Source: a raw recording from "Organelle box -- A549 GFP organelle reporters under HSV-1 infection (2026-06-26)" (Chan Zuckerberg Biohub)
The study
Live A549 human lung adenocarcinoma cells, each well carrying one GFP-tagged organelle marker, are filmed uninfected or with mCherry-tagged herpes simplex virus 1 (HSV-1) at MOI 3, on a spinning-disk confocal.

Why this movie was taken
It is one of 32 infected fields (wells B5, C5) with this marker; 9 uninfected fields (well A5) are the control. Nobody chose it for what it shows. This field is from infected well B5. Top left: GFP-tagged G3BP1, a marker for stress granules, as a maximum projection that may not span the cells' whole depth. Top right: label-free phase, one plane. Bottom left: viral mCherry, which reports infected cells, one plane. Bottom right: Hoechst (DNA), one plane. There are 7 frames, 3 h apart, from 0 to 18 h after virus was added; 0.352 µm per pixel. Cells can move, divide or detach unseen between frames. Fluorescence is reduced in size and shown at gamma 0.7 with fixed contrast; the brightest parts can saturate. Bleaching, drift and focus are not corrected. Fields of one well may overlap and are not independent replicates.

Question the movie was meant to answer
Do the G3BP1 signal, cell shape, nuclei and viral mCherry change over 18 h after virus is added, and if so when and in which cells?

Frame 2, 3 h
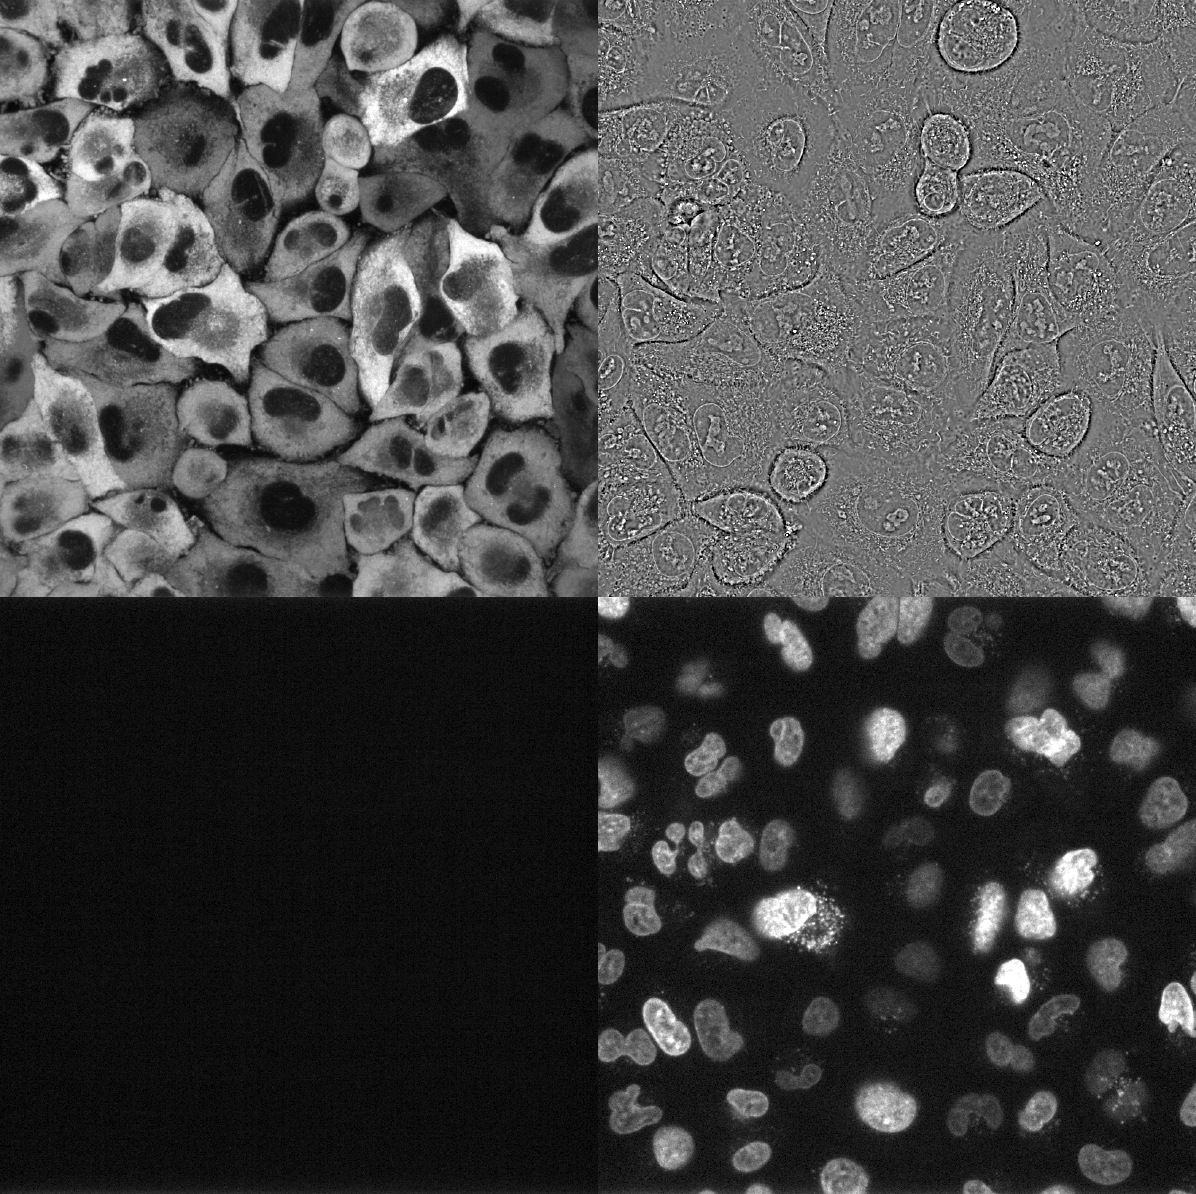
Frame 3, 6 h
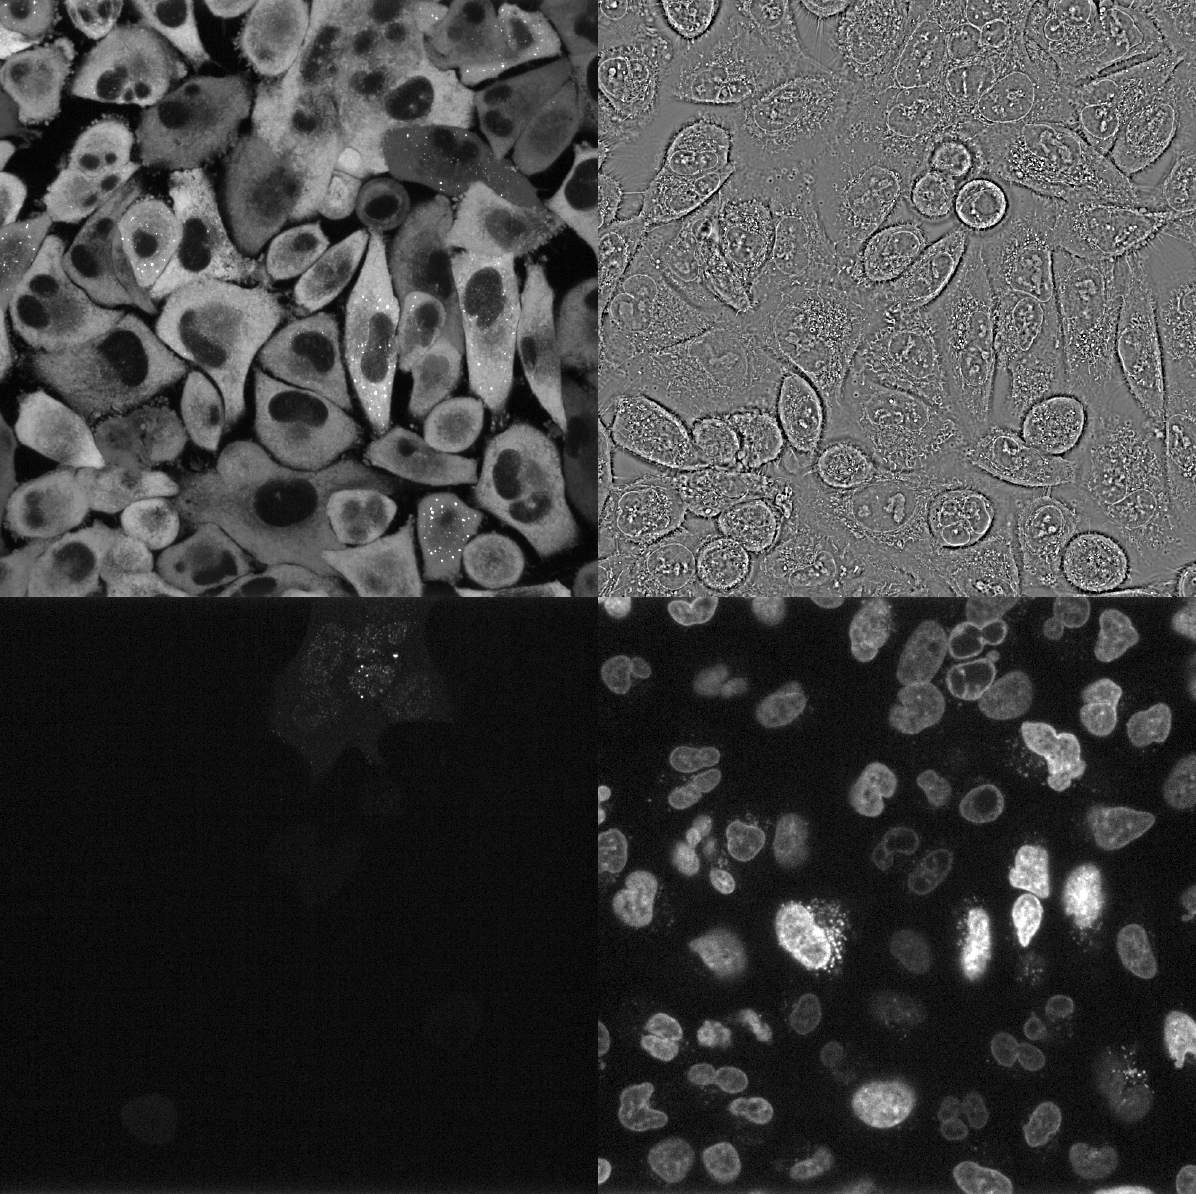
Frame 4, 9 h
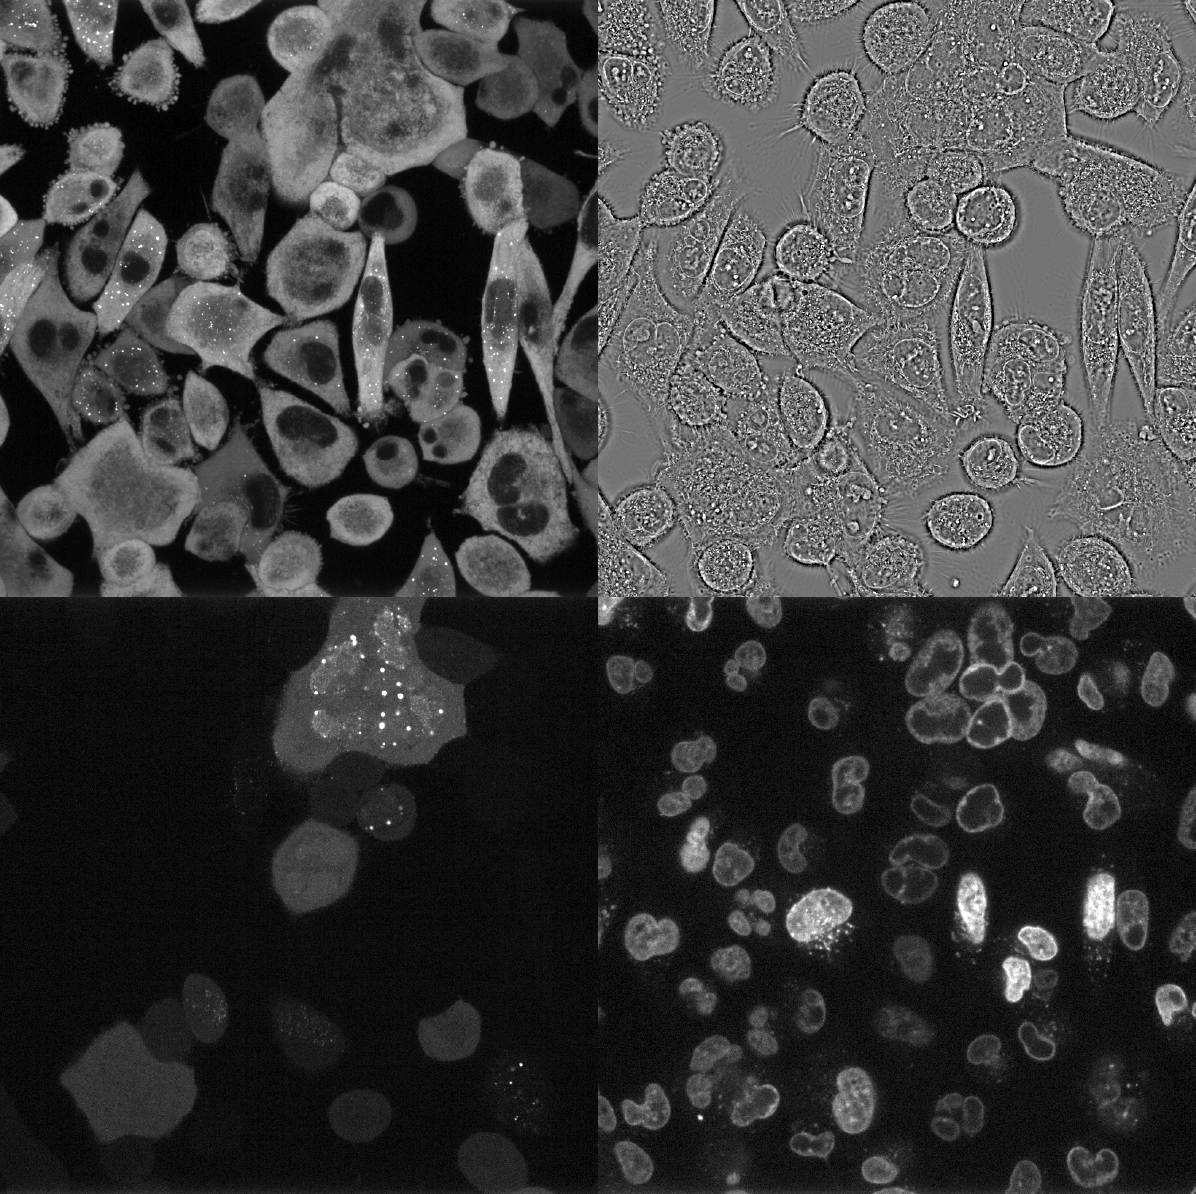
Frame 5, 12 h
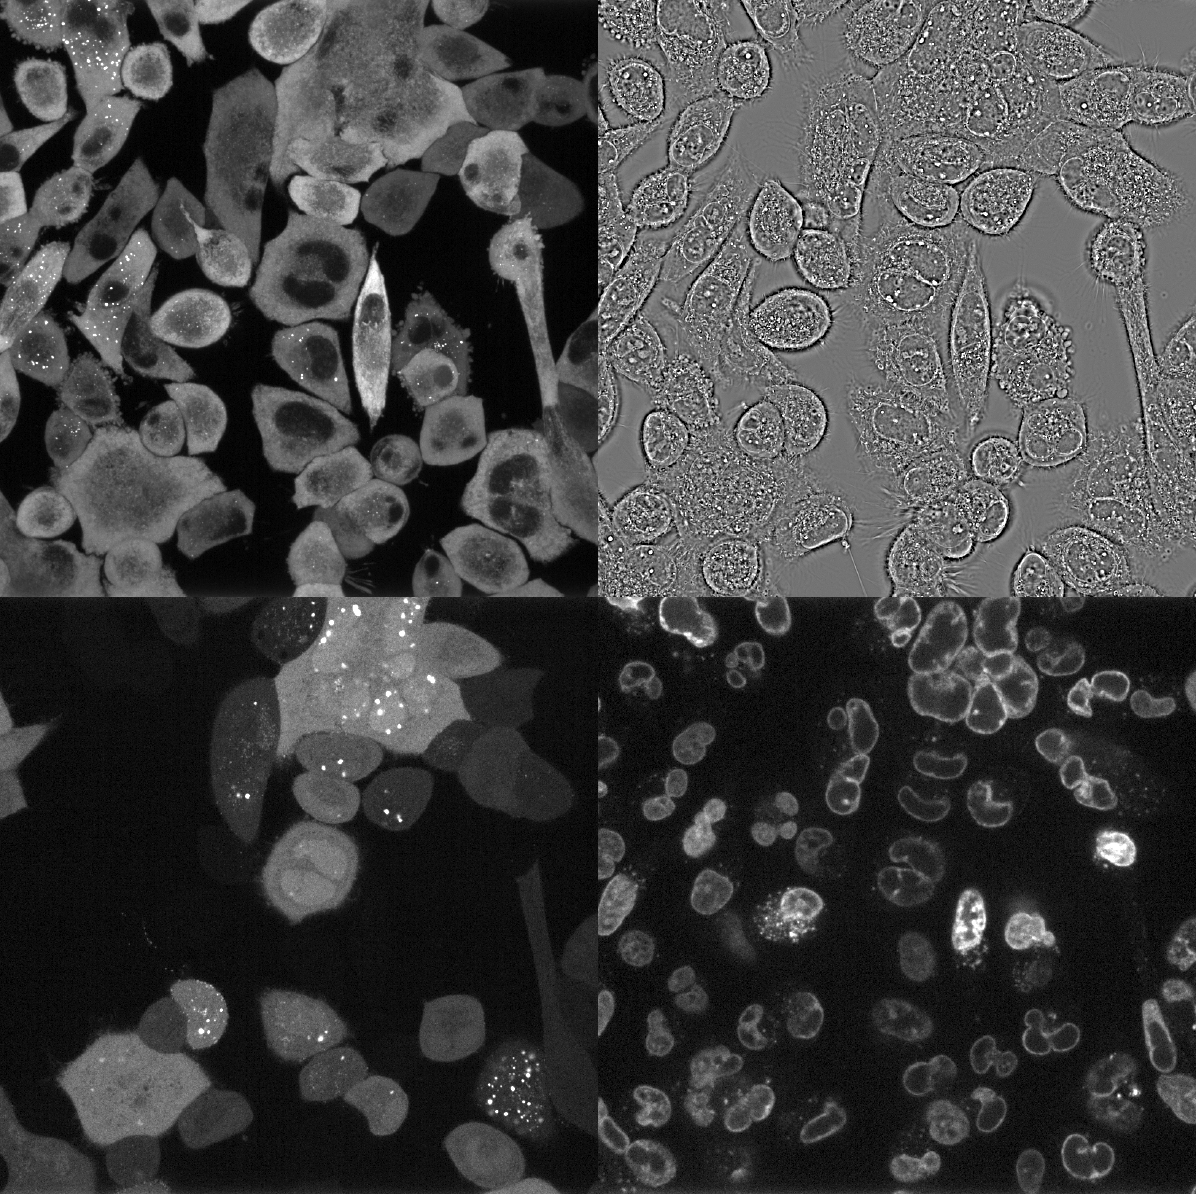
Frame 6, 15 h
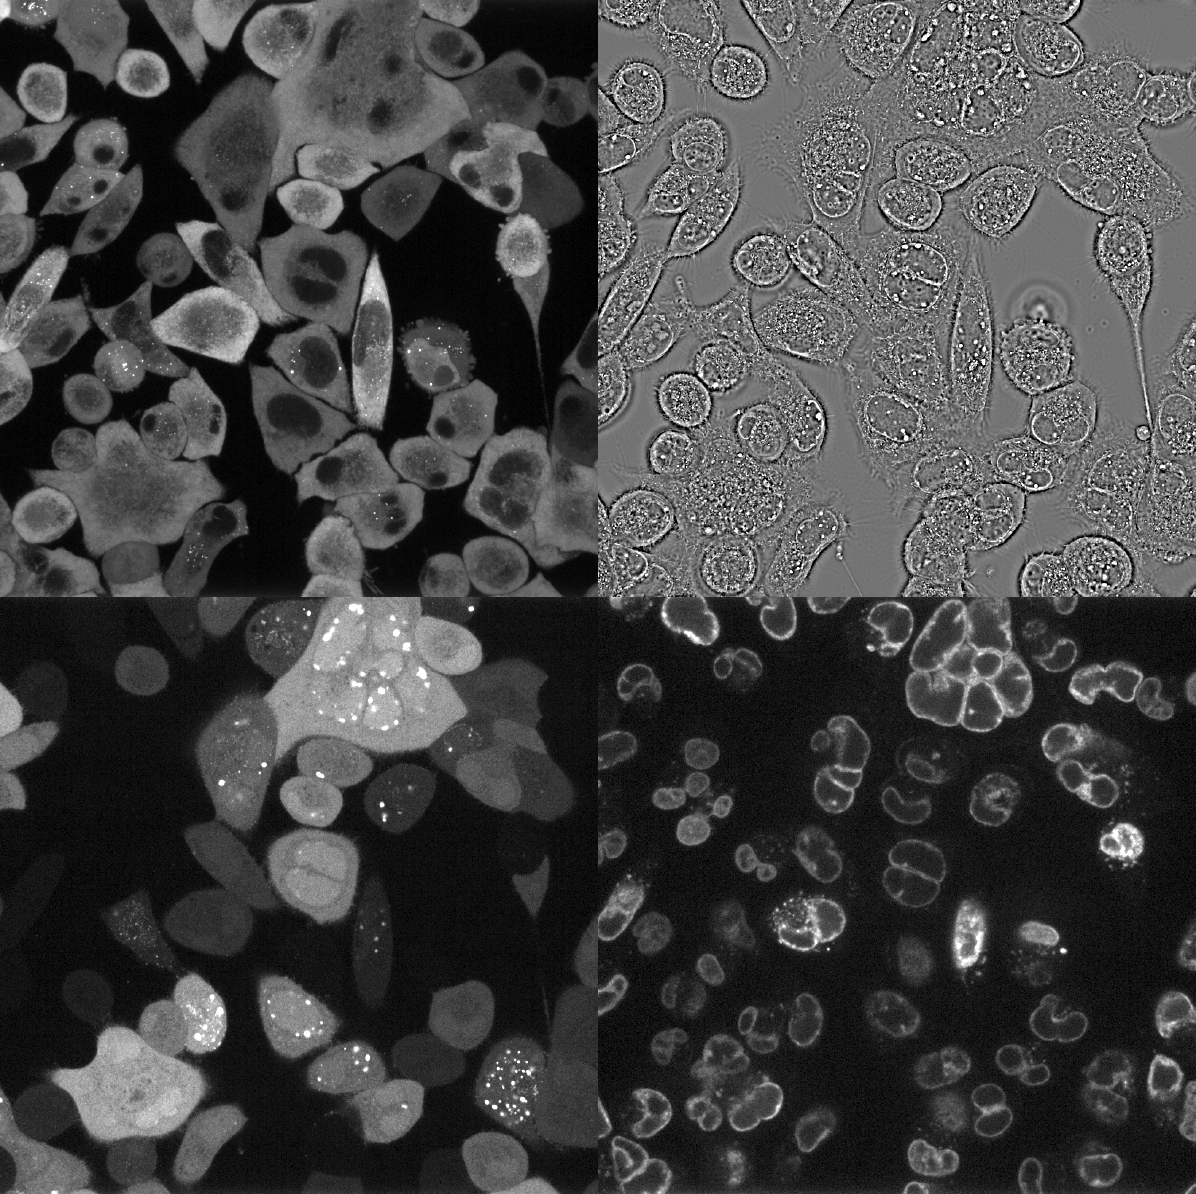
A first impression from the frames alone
G3BP1 granules form and dissolve before viral mCherry becomes visible. Frames: granules appear at 6-9 h in cells without clear mCherry. They have largely cleared by 12 h in three of these cells, which turn faintly positive only at 15 h. The central spindle cell's chromatin gains dark voids as its granules clear. The edge cell has rim chromatin at 9 h while still full of granules, then loses most of them by 15 h with mCherry barely detectable. Established: HSV-1 Us11, ICP34.5 and vhs restrain PKR-eIF2alpha signalling. Inference: a G3BP1 pulse may mark the interval between sensing and viral control, earlier than the reporter does. Ordinary stress recovery or cycling remains possible, and only four cells show this order.

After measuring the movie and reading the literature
G3BP1 granules fade before viral mCherry, sometimes
In 6 of 11 hand-picked lung cells with G3BP1 granules in herpes-infected wells, the granules appeared at 6-9 h and had largely gone before the viral red reporter was clearly visible, while 4 kept granules with little red signal and 1 lost them without turning clearly red.

A549 cells given HSV-1 develop scattered G3BP1 granules from about 6 h. The first reader said that in four cells these form and dissolve before viral mCherry is visible. The order holds in 4 of 4: spots fall to 1-3 by 12 h, when mCherry is within about 1.4 background sd, and mCherry is detectable at 15 h. The broad cell goes 10, 2, 0 spots at 9, 12, 15 h with mCherry 0, 1.6, 72. Two cells may be just turning on at 12 h. The edge cell has no clear chromatin rim at 9 h, and had by then lost most granules while partly leaving the field. The second spindle rounds up, which may exaggerate its loss.

The tests that would decide the meaning are missing: unselected tracking, faster sampling, immediate-early viral protein and phospho-eIF2alpha. What is seen is an order in selected cells, not a cause.

Granule clusters belong to the infected wells: 66 cluster-frames at 6-18 h in three infected fields, 2 in three uninfected fields from one well. Total spot density does not separate them as cleanly. One cell in each other infected field repeats the order: 38 spots to 0 between 9 and 12 h as mCherry rises from 0 to 60; and 15, 10, 4 spots, then 7 as mCherry reaches 87.

Of 11 granule cells measured, 6 follow the order, 4 keep granules while dim and 1 loses them without turning clearly red. Two cells that turn red early had 0-2 spots at 6-18 h, and a late red cell showed no distinct pulse by eye. At 9-12 h spots are densest in mCherry-negative area; by 18 h that is reversed in two of three fields. The phase is therefore not compulsory. Nearly all cell area is positive by 18 h, so later positivity proves little.

Granules usually accompany arrested translation (established knowledge), so late mCherry may follow release of that arrest. Bystander stress, slow infection and RNase L-dependent bodies, which A549 cells can form, remain open. A partial GFP projection and single-plane mCherry could fake part of a loss or a delay, less easily the appearance of granules in infected wells only.

The record has no paper. The nearest opened report counts GFP-G3BP1 granules in HSV-1-infected HT1080 cells, rising at 24-36 h, and calls them dynamic. A review says granules do not accumulate with HSV-1 F or KOS. What remains new is the single-cell order in six selected cells: a new case of a known kind.

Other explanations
These overlap; the figures are separate judgements, not a sum.
1. Translation arrest delays the reporter (about 50%, compatible with the best explanation). Granules mark arrest and mCherry accumulates after release. For: some cells with persistent granules stay dim. Against: cell G cleared without turning clearly red. Translation was not measured.
2. Slow or restricted infection with granules as a side effect (about 30%). For: 2 early red cells lacked granules and cell G lost them without red. Against: loss just before mCherry in the cleanest cell (B5 field 12). Three-hour sampling and few selected tracks cannot exclude it.
3. Bystander stress from retraction or dying neighbours, then later infection (about 20%). For: monolayers retract at 6-9 h in infected wells, not in control fields. Later mCherry does not argue against it, because 90-94% of cell area is positive at 18 h.
4. RNase L-dependent bodies rather than stress granules (about 30%, a question of identity). For: small round foci, and A549 cells can form such bodies. Untested.
5. Ordinary recovery or imaging stress (about 5%): little in 3 control fields, but those are one well with different density.
6. Projection, focus or rounding (about 15% for the whole sequence; likely a contribution in the second spindle). The GFP projection may not span the cell, so granules moving out of range look lost; mCherry is a single plane, so early mCherry in another plane could be missed. Appearance is harder to explain this way because controls were projected alike. GFP granules are not mCherry bleed-through, since they precede it.

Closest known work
Nearest: PMC13431489 (opened passages). HT1080 cells with GFP-G3BP1, HSV-1 MOI 1: replication-dependent stress granules rise at 24 and 36 h, correlate with low translation, are tied to STING-PERK, and are said to vary dynamically in live cells. Same: live GFP-G3BP1 granules with HSV-1. Differs: cell line, percentages of cells in random fields, later times. Left as new: the order of granules and viral reporter in single A549 cells, in 6 selected cells; I did not see that in the passages read.
PMC4810271 (opened): review stating stress granules do not accumulate after HSV-1 F or KOS and form late with vhs-defective HSV-1; lists Us11, vhs, gB and ICP34.5 acting at different times. Here granules are seen in a subset; strain and genotype are not in the record.
PMC6570482 (opened): antiviral programme in rare abortively infected single cells; passages read do not report granules.
PMC6821131 (opened): vhs-null virus triggers PKR and stress granules; no live order in the passages read.
PMC12011305 (opened): HSV-1 activates PKR in A549 cells depleted of ADAR1.
PMC13426940 (opened): stress granules against RNase L-body-like granules in A549 with adenovirus mutants.
PMC9327678 (opened): no PABPC1 foci in vhs-GFP HSV-1 infection.
PMC4690851 (abstract only): poliovirus forms then disperses stress granules.
PMC6052315 (not available).

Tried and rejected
A loose spot detector and total spot density did not cleanly separate infected from control because of perinuclear texture; replaced by spread-spot clusters, which detect visible granule cells and nearly nothing in controls. The threshold was chosen after seeing the data. Hoechst rim index was unusable in saturated nuclei. Cell E's 12-15 h link is ambiguous (a neighbour with mCherry puncta is nearby). Cell G's ellipse covers more than one cell in places and its mCherry is already 6.6 at 9 h, so it is a weak counterexample. No automatic tracking; cells were chosen by eye, so no rate or prediction can be given. Fields come from two infected wells and one control well; no well-level statistics. Contrast was measured on reduced 8-bit data linearised from gamma 0.7; bright granules may saturate, and one grey level is about 1.6 mCherry units near background.

